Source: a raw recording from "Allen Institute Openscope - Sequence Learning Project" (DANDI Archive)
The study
Head-fixed mice on a running wheel passively watch three 2 s greyscale natural movie clips (A, B, C) while two-photon imaging covers four visual cortical areas at two depths each. Random-order sessions come before and after training on a repeated A-B-C sequence. The study asks whether cortical neurons come to predict a learned sequence, and whether this is common to several areas.

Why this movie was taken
It is one routine excerpt of many, not chosen for its content, from a random-order session with three earlier training sessions on record, 12 min in. Awake female mouse 688425 (149 days, Cux2-CreERT2;Camk2a-tTA;Ai93), posteromedial visual cortex (PM), 175 µm deep. GCaMP6f in upper-layer excitatory neurons brightens when a cell fires. Left: fluorescence. Right: same field as dF/F against each pixel's clip median, 0% black to +51% white; speckle is noise. 142 frames, about 0.42 s apart, each averaging 4 raw frames; 59.32 s; 1.2 µm pixels; motion-corrected, smoothed. Onsets (s): B -1.2, grey 0.8, B 2.8, grey 4.8, A 6.8, grey 8.8, B 10.8, grey 12.8, A 14.8, A 16.8, B 18.8, grey 20.8, A 22.8, C 24.8, A 26.8, C 28.8, A 30.8, grey 32.8, C 34.9, A 36.9, C 38.9, grey 40.9, C 42.9, A 44.9, C 46.9, B 48.9, grey 50.9, grey 52.9, A 54.9, C 56.9, B 58.9. The mouse runs at 7-14 cm/s (3 s means).

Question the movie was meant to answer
Which cells change in brightness, when, and does any activity follow particular clips, grey screen or running?

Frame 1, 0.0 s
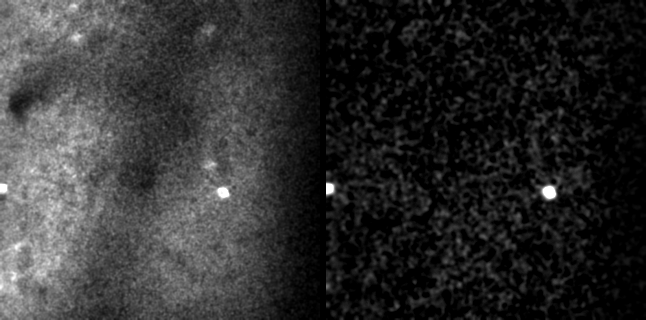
The system is layer 2/3 of PM, a higher visual area where excitatory neurons receive input from primary visual cortex, other cortical areas and thalamus. When one of these neurons fires, calcium enters through voltage-gated channels and binds GCaMP6f, which brightens within tens to hundreds of milliseconds and fades over roughly a second after a burst, so the signal is a smoothed trace of spiking. In other recordings, upper-layer firing is sparse, and running and arousal shift its gain. This excerpt probes whether individual cells follow a clip, the grey screen or running; because the order is random, the next clip cannot be reliably predicted.

The mouse is 1.2 s into clip B, and the network is mostly quiet with two strongly active exceptions. One compact, soma-sized source right of centre and another cut by the left edge both saturate the dF/F scale, so these two probable neurons are well above their own medians and have probably just fired bursts. A few other spots glow in fluorescence without rising in dF/F, which fits resting indicator rather than firing. The diffuse haze is probably neuropil, and its dark patches are probably blood-vessel shadows. Clip B could be driving the pair, but running or spontaneous bursting fits a single frame equally well.

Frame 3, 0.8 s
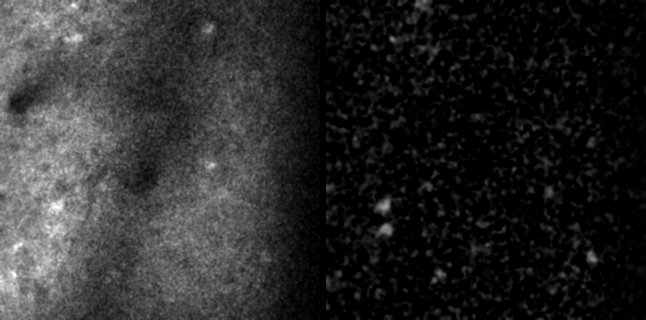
Firing passes from one sparse set of probable neurons to another as clip B ends. The two sources active at the start stop firing strongly and clear their calcium: the right-of-centre one has lost more than half its rise by 0.4 s, the left-edge one falls more slowly, and both are close to baseline by 0.8 s. This rapid decay fits GCaMP6f after a brief burst, with calcium being pumped out and buffered. Because they fall while B is still playing, neither was held active by the clip as a whole, though a particular scene within it could have driven them.

On the left side of the field, another source brightens at 0.4 s and stays up, and a close neighbour joins by 0.8 s. Both rises are moderate, suggesting fewer spikes, and fainter spots elsewhere remain tentative. The first rise precedes grey, so the screen change cannot explain it; the neighbour's appears just at the transition, too early for a secure grey response. Late-B content, running-related gain or spontaneous firing all remain possible.

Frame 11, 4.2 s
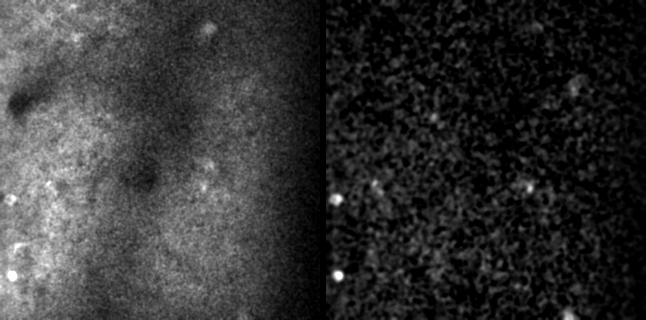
Sparse firing keeps moving between probable neurons through grey and into the next clip B. The left-side pair is back near baseline by 1.3 s, so grey does not sustain it. By then two others have fired: one near the left edge and a strongly saturated one in the lower middle. Both are fading at 2.1 s and gone by 2.5 s, as expected for a brief burst. A weaker upper-left source follows the same course within this grey. A third source, between the first two, is up at 2.1 s, dips, then brightens again at 2.9 s, suggesting renewed firing. Grey onset could have triggered the sources up at 1.3 s, but one transition cannot separate that from spontaneous bursting.

Two left-edge sources rise 0.6 s into B and clear. After a quiet moment at 3.8 s, two others by that edge saturate at 4.2 s, 1.4 s into B, with weaker ones elsewhere. At a similar point in the previous B, a source right of centre saturated; that site now rises only weakly, and the clearer source near it lies about 26 µm away, so it is another cell. Scene locking is therefore not established. A faint, diffuse lift at lower left may be neuropil activity or slight axial motion.

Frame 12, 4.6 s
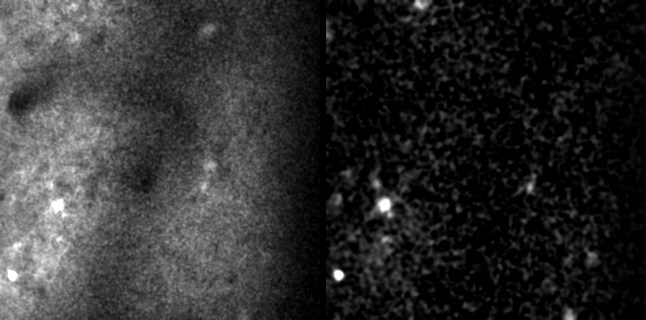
Firing moves on again within the same clip B, now 1.8 s old and still before grey. The upper of the two left-edge neurons falls from saturation to a weak rise in one 0.4 s step, while the lower stays saturated. The first probably fired a brief burst and is clearing its calcium, whereas the second probably kept spiking or fired more, though clipping hides any partial decay. A small axial shift could exaggerate the drop.

A short way inward from that edge, another probable neuron goes from at most a faint rise to saturation. The small spots beside it could be its dendrites or neighbouring processes; one was already up at 4.2 s, so not all the local activity began with this burst. A source at the top edge also rises, while the one right of centre dims. A source at the same left-side site also rose late in the previous B, which makes a late-scene response possible, but two repeats do not establish one. Grey cannot be the cause.

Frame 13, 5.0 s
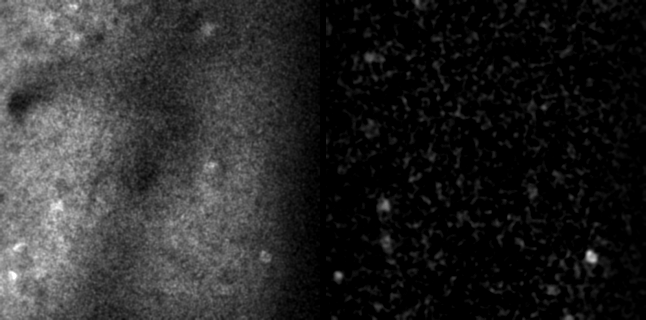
The two bursting neurons on the left wind down as a different cell fires across the field, while clip B gives way to grey at 4.8 s. Both left-side cells drop from saturation to a moderate rise in one 0.4 s step, so their strong firing has probably stopped and calcium is clearing. The small spots beside the inner cell fade with it, which fits them being its processes, and the diffuse lift around them weakens too. A slight focal shift could add to this shared loss.

Toward the lower right, another neuron goes from a faint rise to a strong one. Its fluorescence now forms a small ring, as expected of a soma whose nucleus largely excludes GCaMP6f. Only about 0.2 s of grey has passed, enough for a response to the clip ending, but the faint rise at 4.6 s suggests that its firing began during late B. Nothing yet shows a population-wide response to grey.

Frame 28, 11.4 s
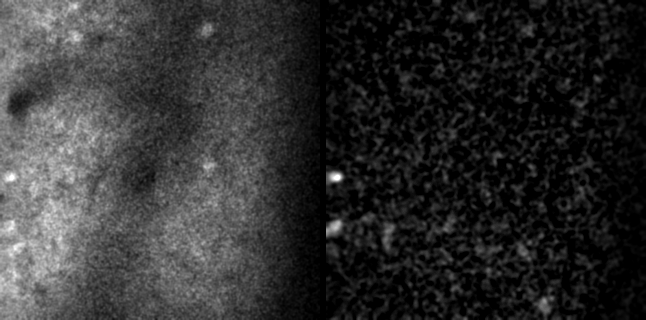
Activity keeps passing among small sets of probable neurons as grey gives way to A, grey again, then B. The lower-right cell and the left-side pair have cleared by 5.9 s, when, 1.1 s into grey, two others are up: one left of centre with a process-like extension, another at the bottom edge. A different cell near the upper-right corner fires at 7.2 s, 0.4 s into A; at 8.4 s only weak rises remain, one at the 5.9 s left-of-centre site.

The largest events straddle the next transition. A right-of-centre soma goes from quiet to strongly active at 8.8 s, just as A ends, and is already fading at 9.3 s; it rises too early for a secure response to the grey. Then, 0.5 s into grey, a left-of-centre soma saturates with what is probably a dendrite, and the lower-middle cell of the first grey rises again. Those two partners are gone by 10.1 s while the saturated soma declines more slowly, fitting a bigger burst. The upper-left source of the first grey also rises briefly. A's offset could be the trigger, but chance coincidence remains possible.

Now, 0.6 s into B, two left-edge sources are active, and an elongated spot brightens faintly on the left without the soma above it, so it is probably a neighbour's process.

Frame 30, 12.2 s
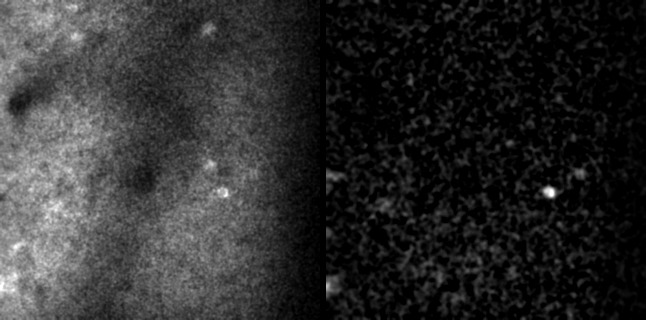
Firing hands over from the left-edge neurons to a soma right of centre during clip B. This soma shows no clear rise at 11.4 s, is up by 11.8 s, and is stronger at 12.2 s, 1.4 s into the clip. Its fluorescence forms a small ring, as expected when GCaMP6f is largely excluded from the nucleus, and the climb suggests spikes continuing over several hundred milliseconds. A spot beside it rises weakly and could be a neighbour or a process.

The upper left-edge source stays saturated to 11.8 s, then falls to a weak rise in one step, probably because its burst ended. The lower one is nearly gone too, while another brightens near the lower-left corner.

This is the soma that saturated 1.2 s into the first B. In the second B its site rose only weakly at 1.0 to 1.4 s, while a different cell about 26 µm away was moderately active. Two clear responses and one weak one at the same clip phase fit scene-locked drive with variable gain, though chance is still possible. Grey has not yet begun.

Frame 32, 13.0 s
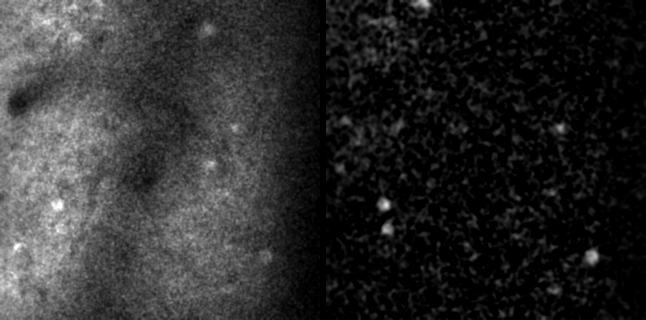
Late clip B now seems to recruit a recurring sequence of neurons. The right-of-centre soma falls almost to baseline by 12.6 s as its burst ends, while a left-side soma goes from no clear rise to saturation 1.8 s into B and a source at the top edge brightens. By 13.0 s, 0.2 s into grey, the left soma is fading, a close neighbour below it has risen, and a lower-right cell has climbed from faint to strong.

This closely resembles 4.6 to 5.0 s, when sources in the same regions acted in nearly the same order and at the same clip phase. The left soma and its neighbour also recall the pair late in the first B. Scene-locked drive is therefore now more likely than coincidence or running alone, although cell identity and clip specificity are unproven. The lower-right cell again begins rising before grey, which argues against an offset-only trigger; the neighbour's rise could be either.

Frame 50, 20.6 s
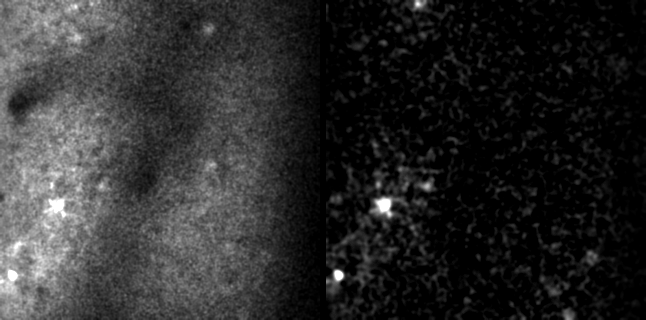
The same late-B group fires again, making scene-locked visual drive the best explanation. At 20.6 s, 1.8 s into B, the left-side soma saturates, the top-edge source rises and the lower-right cell begins to brighten before grey, all in the positions they held at 13.0 s. A lower-left neuron also saturates, where one did at 4.6 s. The two matching earlier B clips followed grey, whereas this one followed A, so the group needs no preceding grey. The soma is silent at 16.8 s, as the first A ends, which favours B over a general clip-end signal; C remains untested. Short extensions around it are probably proximal dendrites. The right-of-centre B soma, however, shows no clear rise in this B.

A shows signs of its own cells. The upper-right-corner cell of 7.2 s rises again 0.3 to 0.4 s into both As, and another upper-right cell is up late in each, strongly at 16.8 s. In the grey before them, a left-of-centre soma stays strongly active from 13.5 to 14.7 s, a second joins by 14.3 s, and the upper-left source of the earlier greys returns. By 18.1 s, mid-A, the field was nearly quiet despite running, so locomotion alone does not drive firing. The second grey soma is moderately active again now, so grey is not its only trigger.

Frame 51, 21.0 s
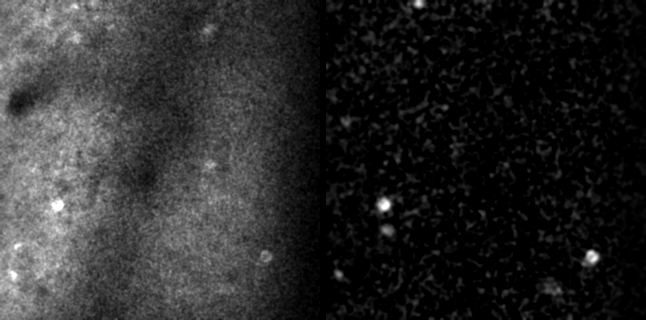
The recurring late-B group completes its handover on this third full repeat, strengthening the case for scene-locked drive. By 21.0 s, the lower-right cell has climbed from faint to strong, with the ring of a nucleus-excluding soma, and the neighbour below the left soma has risen from no clear signal, as both did at 13.0 s. The left soma remains bright but is starting to dim, so its burst is probably ending, while the top-edge source stays active. Grey began only 0.2 s ago and each frame averages about 0.4 s, so the neighbour could be answering late B or its offset; the lower-right cell had again started earlier.

The lower-left neuron drops from saturation to a moderate rise, as after a brief burst. The left soma's probable dendrites and the surrounding haze fade faster than its body. Thin processes clear calcium quickly and neuropil input may have stopped, although a slight focal shift could contribute.

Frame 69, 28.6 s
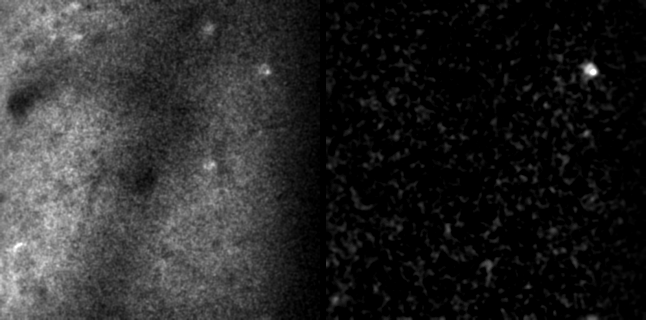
Clip A now clearly has early and late responders of its own. The late-A cell at the upper right rises moderately at 24.8 s, just as A ends, and strongly at 28.6 s, 1.8 s into the next A and before C begins; it sits where a cell was active at 8.4, 16.8 and 18.5 s, so it has risen late in all five As so far. The cell nearer the upper-right corner rises at 23.1 s, 0.3 s into A, and weakly at 27.3 s, at its 7.2 s position. These As followed grey, A and C, so scene-locked drive fits better than a response to the transition.

The late-B group is quiet at the end of both A clips, supporting selectivity over a general end-of-clip signal. During the first C, corner sources at upper right and lower left and one at the bottom edge lead from 25.2 to 25.7 s; at 26.1 s a different left soma saturates beside weaker sources, and these clear by 27.3 s. An upper-left soma, already rising late in C, saturates at 26.9 s, 0.1 s into A, and is fading at 27.3 s; late-C drive is likelier than a response to A. In the 20.8 s grey, the left-of-centre source of 14.3 s and the upper-left grey source are both moderately active again, which supports a grey-linked response.

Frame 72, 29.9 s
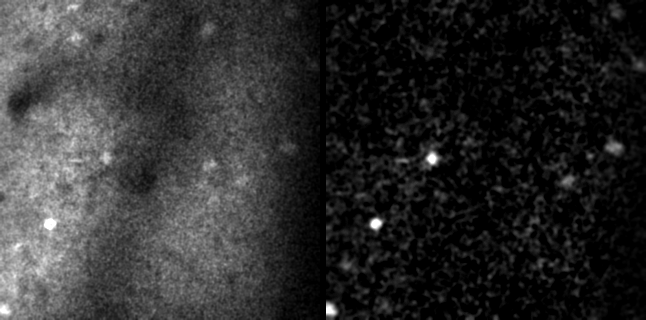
Early clip C brings abrupt, strong firing in two somata after clip A's late responder falls silent. The upper-right cell drops sharply by 29.0 s, 0.2 s into C, and has no clear rise by 29.4 s, so its burst probably ended around the A-to-C change. That fits drive from late A, not a response to C.

A neuron cut by the lower-left corner is strongly up by 29.4 s, as it was in the first C. By 29.9 s, 1.1 s into C, two compact somata, one left and one left of centre, go from no clear rise to saturation within one 0.4 s step, while two right-side sources rise weakly. The left soma saturated at the same spot 1.3 s into the first C, when the left-of-centre site rose more weakly. This repeated synchrony probably reflects shared scene input, though two repeats leave coincidence possible.

A source at the upper-right corner rises moderately at 29.4 s, as it did 0.4 to 0.9 s into the first C. It lies about 34 µm from the early-A cell, so it is a separate C responder and does not weaken that cell's preference for A.

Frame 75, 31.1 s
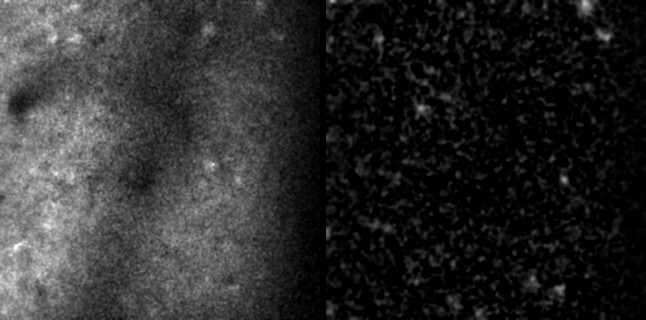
The early-C burst ends cell by cell, and a different pair near the upper-right corner fires as A begins. The left-of-centre soma and the lower-left corner neuron have already fallen from their peaks by 30.3 s, while the left soma brightens further, then shrinks to a small bright core and shows no clear rise by 31.1 s. Shared scene input may therefore have started the two somata together but driven the left one longer. Its final drop within one 0.4 s step is steep even for GCaMP6f, so a slight focal shift may contribute.

Two other cells act briefly late in C: one right of centre at 30.3 s, one in the lower middle at 30.7 s.

At 31.1 s, 0.3 s into A, two neighbours near the upper-right corner rise moderately. One has now risen early in all six As so far, after grey, A or C, and the other in most of them, while both stay silent in the Cs; the corner source active in C is a separate cell. Early-A drive is therefore well supported for the first of the pair.

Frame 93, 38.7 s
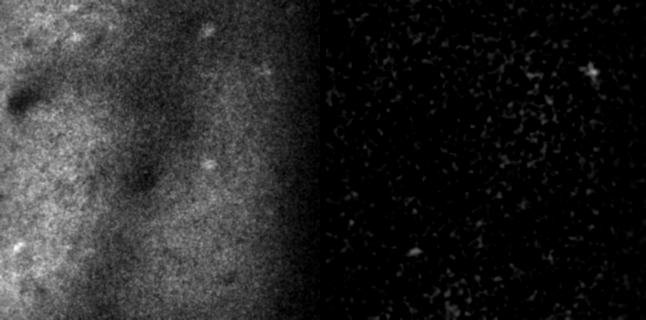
Clip-linked firing recurs in both A and C. The upper-right late-A cell is moderately active at 32.4 s and strong at 32.8 s, as A ends, and rises again at 38.7 s, 1.8 s into the next. Those clips lead to grey and to C, and the cell rises before either change, so a late-A scene is its likeliest drive. The early-A cell also returns, 0.1 to 0.5 s into A.

The C group plays through again, now after grey. The upper-right corner source saturates at 35.3 s, the lower-left corner at 35.8 s, and the compact left soma at 36.2 s, 1.3 s into C, with right-side sources beside it. The same sites acted in this order before, so scene-locked drive is now strongly supported. An upper-left soma saturates at 37.0 s, 0.1 s into A, and is fading at 37.4 s. It did the same at 26.9 s, but is silent as A follows grey or A, so it answers the end of C rather than A.

In the grey at 33.7 s, a left-edge neuron and two left-of-centre sources are active, then largely clear by 34.9 s. The lower of the two occupies the 14.3 and 22.3 s site, so it also fires in grey after A; the upper was weakly active early in A, so grey is not its only trigger.

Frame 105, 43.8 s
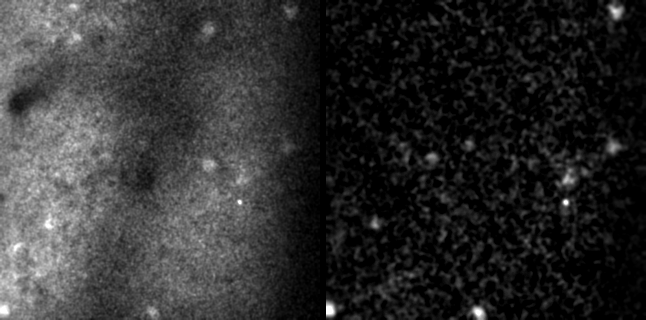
C recruits the same group in two more clips, strengthening the case for scene-locked drive. Sources in the upper-right and lower-left corners are active at 39.5 s, 0.6 s into C, and again, with several others, at 43.8 s, 0.9 s into the next. Both have now risen early in all five Cs, which followed A or grey, so shared scene input explains the recurrence better than the preceding screen does.

The left soma follows in turn: it saturates at 40.0 s, 1.1 s into C, stays up at 40.4 s, is silent by 41.2 s, and is rising at the same spot at 43.8 s. The upper-left soma seen at the two C-to-A changes begins by 40.4 s, saturates in the last frame of C and stays saturated 0.3 s into grey. Its firing therefore starts within late C and does not need A to follow; C's offset may add drive. The upper-left grey source rises moderately at 41.2 s, in grey after C as in greys after A and B, and the rest of that grey is nearly silent. A tiny saturated punctum at 43.8 s is too small for a soma, perhaps a process.

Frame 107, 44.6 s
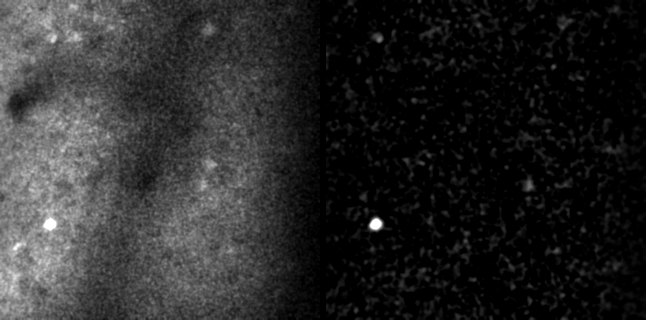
The early-C group hands over to the left soma, completing much the same order as in the previous C and making scene-locked drive more convincing. This soma goes from a faint rise to saturation by 44.2 s, 1.3 s into C, and is still saturated at 44.6 s, before A begins. It probably kept spiking or fired a large burst, though clipping hides any early decay. The corner and bottom-edge sources fall sharply by 44.2 s and are gone at 44.6 s, so their firing ended while C still played: each cell seems to follow a portion of the clip, not its whole duration.

A small source right of centre flashes at 44.2 s and is faint one frame later, consistent with a brief burst; a cell in that region also fired in late C at 30.3 s. The tiny punctum has faded, as a transient in a thin process would. An upper-left source now rises weakly, probably the neuron that began late in the previous C, so neither rise needs C's offset.

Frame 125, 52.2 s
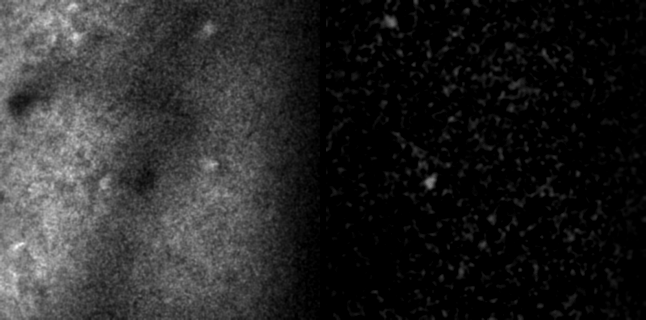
Scene-linked firing recurs through A, C and B, and grey-linked cells become active afterwards. The upper-left late-C soma saturates as A begins at 45.0 s; the early-A cell rises beside the corner then, and the late-A cell by 46.7 s, with a nearly quiet field between. In C the corner sources lead, and the compact left soma saturates at 48.0 to 48.4 s at its 44.6 s position. It has now responded in all six C clips.

B then drives the right-of-centre soma of the first and third Bs, from 49.6 s to a strong peak at 50.1 s. The late-B left soma saturates at 50.5 s and is fading at 50.9 s, when its neighbour, the top-edge source and the lower-right cell are up. This B followed C, earlier ones grey or A, so shared scene input explains the group better than the preceding screen.

In grey, the upper-left source rises by 51.3 s, as in most earlier greys, and by 52.2 s a left-of-centre source is moderately active with a faint process. That second site was up in greys after B (2.1, 14.3, 22.3 s) and also after A (33.2 to 34.5 s), so a grey-linked response fits better than an after-effect of B. It fires weakly or not at all in other greys and sometimes during clips, so neither account is complete.

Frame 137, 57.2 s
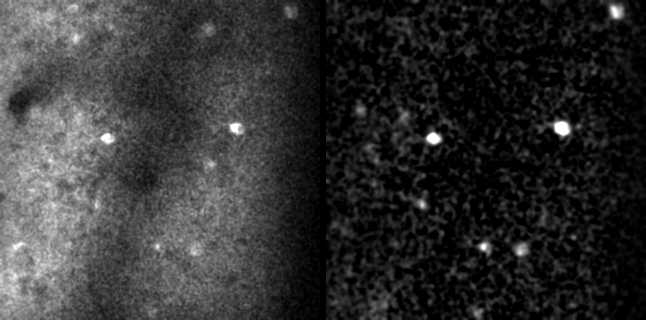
A left-of-centre neuron keeps firing through the long grey, and near-quiet A then gives way to a burst at the start of C. The source rising at 52.2 s saturates at 53.0 s, is still saturated at 53.9 s, 3 s after B ended, and is fading by 54.7 s. Its crescent fits a soma with a dim nucleus. Because it fires across the grey-to-grey boundary, a brief B after-effect looks less likely than grey-linked or spontaneous firing. A moderate rise at the same spot 1.5 s into A argues against exclusive grey drive. The upper-left grey source also stays up until about 53.0 s.

The neighbour above it, one of the 14.3 s pair, fires strongly at 53.4 s, where the screen did not change. It then saturates at 57.2 s, 0.3 s into C, so grey is not its only trigger. A right-of-centre soma saturates with it, but had begun to rise at 56.8 s, as A ended, and also fired at A's end at 8.8 s; late-A drive with an unreliable response, or a change response, could explain it. Two lower-middle sources and the upper-right corner C source are up too. The early-A cell rises at 55.1 s, and the late-A cell is active at 56.4 s and gone by 57.2 s.

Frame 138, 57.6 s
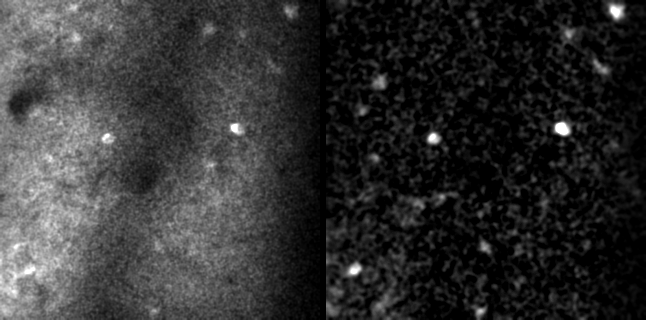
Part of the early-C group builds up again while the burst at clip onset starts to end cell by cell. At 57.6 s, 0.7 s into C, the upper-right corner source stays strong, as in every earlier C, the lower-left corner neuron rises moderately, and a bottom-edge source rises a little. C now follows A, as at 38.9 s, so this repeat adds support for scene-locked drive. A lower-left neuron goes from no clear rise to a strong one within one step, but it lies about 56 µm from the corner neuron, and its site rose only weakly in one earlier C, so it is a new recruit here and not part of the recurring group.

The left-of-centre neuron dims from saturation and its ringed soma becomes clearer, so its firing has probably slowed or stopped. The right-of-centre soma remains saturated, suggesting a larger or longer burst, though clipping could hide early decay. One of the two lower-middle sources has cleared and the other has faded. The left soma that fires 1.1 to 1.5 s into C is not yet clearly active, as its usual timing would predict.

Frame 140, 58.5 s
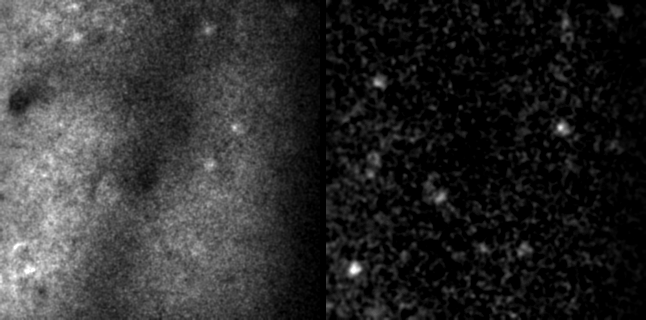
The burst winds down cell by cell while C is still playing, so firing again follows parts of the clip rather than its whole length. The left-of-centre neuron has no clear rise by 58.1 s, while the right-of-centre soma shrinks to a small bright core and is only moderately active at 58.5 s, probably after a larger burst. The upper-right corner source lasts until 58.1 s, then nearly clears; a slight focal shift could sharpen these drops.

The lower-left neuron instead strengthens to 58.1 s, 1.2 s into C, before dimming. A soma-sized source left of centre rises briefly alongside it, at a site that also rose about 0.9 to 1.1 s into several earlier Cs. The left soma that saturated in all six earlier Cs shows at most a faint rise, and the lower-left neuron, about 60 µm away, is not that cell. Its drive is therefore reliable but not obligatory, and adaptation, arousal or focus could explain the miss.

An upper-left source is moderately active from 57.6 to 58.5 s, but it lies about 50 µm from the late-C soma, whose own site shows no clear rise.

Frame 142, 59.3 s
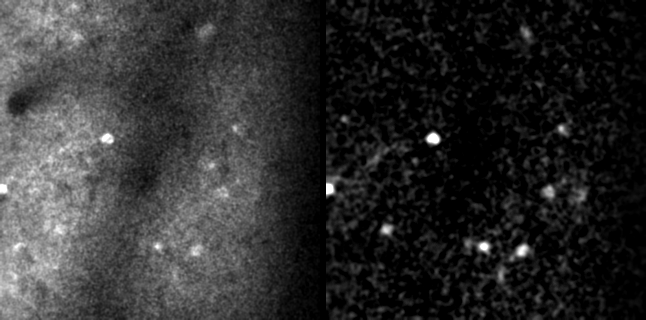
Firing is handed from the last late-C cells to a strongly active set, partly the one that fired 2 s earlier, as C switches to B at 58.9 s. The lower-left neuron and the left-of-centre source largely clear by then, while a left soma, silent at 58.1 s, saturates and is already fading by 59.3 s. It sits at the neighbour's place in the late-B pair, and rose more weakly at the previous C-to-B switch. It could be answering the end of C, the change of clip or the first B scene; with frames averaging about 0.4 s, these cannot be separated.

By 59.3 s, 0.4 s into B, a left-of-centre soma climbs from a faint rise to saturation, and two lower-middle sources strengthen. All three also fired 0.3 s into the preceding C, so a response to clip change, or renewed bursting, fits them better than B content. A left-edge neuron goes from no clear rise to saturation at the site active 1.2 s into the first B, and the right-of-centre B soma rises moderately. Those two are candidates for B drive, though the left-edge cell rose only weakly or not at all in the three other Bs.

The recording ends before the late-B group could be tested again. Recurrence at matching clip phases favours scene-locked drive over running, and nothing here demonstrates prediction.

